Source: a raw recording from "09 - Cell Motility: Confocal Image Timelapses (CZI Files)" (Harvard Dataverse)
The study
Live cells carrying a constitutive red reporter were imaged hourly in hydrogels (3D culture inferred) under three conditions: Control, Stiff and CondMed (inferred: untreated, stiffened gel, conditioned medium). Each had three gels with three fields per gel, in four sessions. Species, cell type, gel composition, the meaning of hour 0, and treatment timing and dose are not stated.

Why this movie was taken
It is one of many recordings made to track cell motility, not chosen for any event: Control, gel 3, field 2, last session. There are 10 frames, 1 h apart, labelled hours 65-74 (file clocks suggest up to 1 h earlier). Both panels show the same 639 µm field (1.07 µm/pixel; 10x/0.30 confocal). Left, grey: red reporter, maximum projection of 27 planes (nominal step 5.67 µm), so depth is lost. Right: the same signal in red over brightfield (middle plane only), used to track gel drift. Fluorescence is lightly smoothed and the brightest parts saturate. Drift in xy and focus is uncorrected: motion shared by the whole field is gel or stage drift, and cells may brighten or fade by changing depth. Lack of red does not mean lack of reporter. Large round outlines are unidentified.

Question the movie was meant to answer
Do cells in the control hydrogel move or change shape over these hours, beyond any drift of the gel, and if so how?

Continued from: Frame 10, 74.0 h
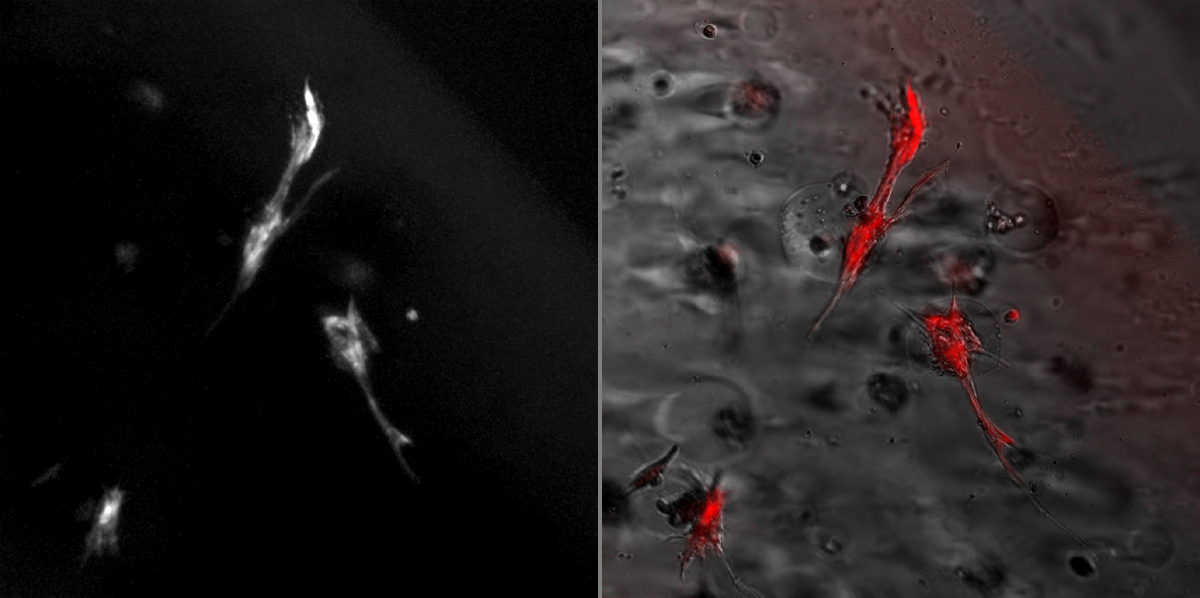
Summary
These cells hold their bodies in place while loading and, mostly, withdrawing long arms. Adhesion, actomyosin tension and protrusion probably drive this, though none was imaged. The multipolar cell's tail draws in first, by about 35-40 µm in brightfield from 65 to 66 h, then stalls. The lower paired cell's side branch first fills further with reporter, to 67 h. It then withdraws between 67 and 71 h with a pause near 70 h, leaves a beaded thread, briefly refills along it at 72 h, empties again at 73 h and stops at 74 h, several tens of micrometres shorter. In parallel, the stellate cell pushes out a side arm at 66 h, then loses a curved upper arm of 30 µm or more over about five hours and draws most of the new side arm back. Its bright core later tilts by roughly 15-25 degrees. The multipolar cell's left arm shortens by about 12 µm and is blunt by 70 h, and its upper spike shortens by about 10 µm. The upper paired body's free tip retracts by about 10 µm, recovers as a thin point by 70 h, then ends roughly 15 µm shorter. Reporter dims across the field to 70 h and brightens afterwards, as it does in two other control gels at the same hours. Focus also shifts, so faint tails and threads that appear from 71 h are not secure evidence of growth. No cell clearly migrates or divides.

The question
Yes for shape; no clear evidence for body movement. Comparing 67, 70 and 74 h, the side branch shortens in both reporter and brightfield, and it ends shorter although the field has brightened. The stellate cell's upper arm likewise does not return when brightness recovers. Relative to the gel, the spread cells' bodies end within about 2-4 µm of their 65 h positions. In two other control fields most bodies also stay within about 10 µm, though one cell that remodels its ends shifts by about 19 µm. This resembles fibroblasts in collagen, which extend and retract processes on the spot and rarely translocate [PMC2764386], though the cell type here is unknown. Small shifts, or movement along depth, could be missed in nine hours. With few cells, the movie cannot show how stiffening or conditioned medium would change this.

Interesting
1. The multipolar tail's thread at 71-74 h runs along nearly the same path, almost as far as its 65 h tip. The cell may reuse a track it opened in the gel, but a retraction fibre coming back into focus is at least as likely, since nearby particles change focus at the same time. Confidence in regrowth is low. A membrane label, fluorescent gel and brightfield stacks would separate these.

2. The multipolar cell's body and flank processes lie within a large round outline in projection, while its tail extends outside. The outline could be a softened or degraded pocket that favours spreading, or an unrelated object at another depth. Confidence is low. Optical sections of labelled gel, with and without a protease inhibitor, would test it.

3. Side-branch retraction does not displace the body, whereas the stellate cell's core tilts after its upper arm goes. Released tension may be balanced by other adhesions in one cell and less fully in the other. Confidence is moderate for the uncoupling and low for the cause. Traction imaging with embedded beads, laser cutting of one arm and myosin inhibition would help.

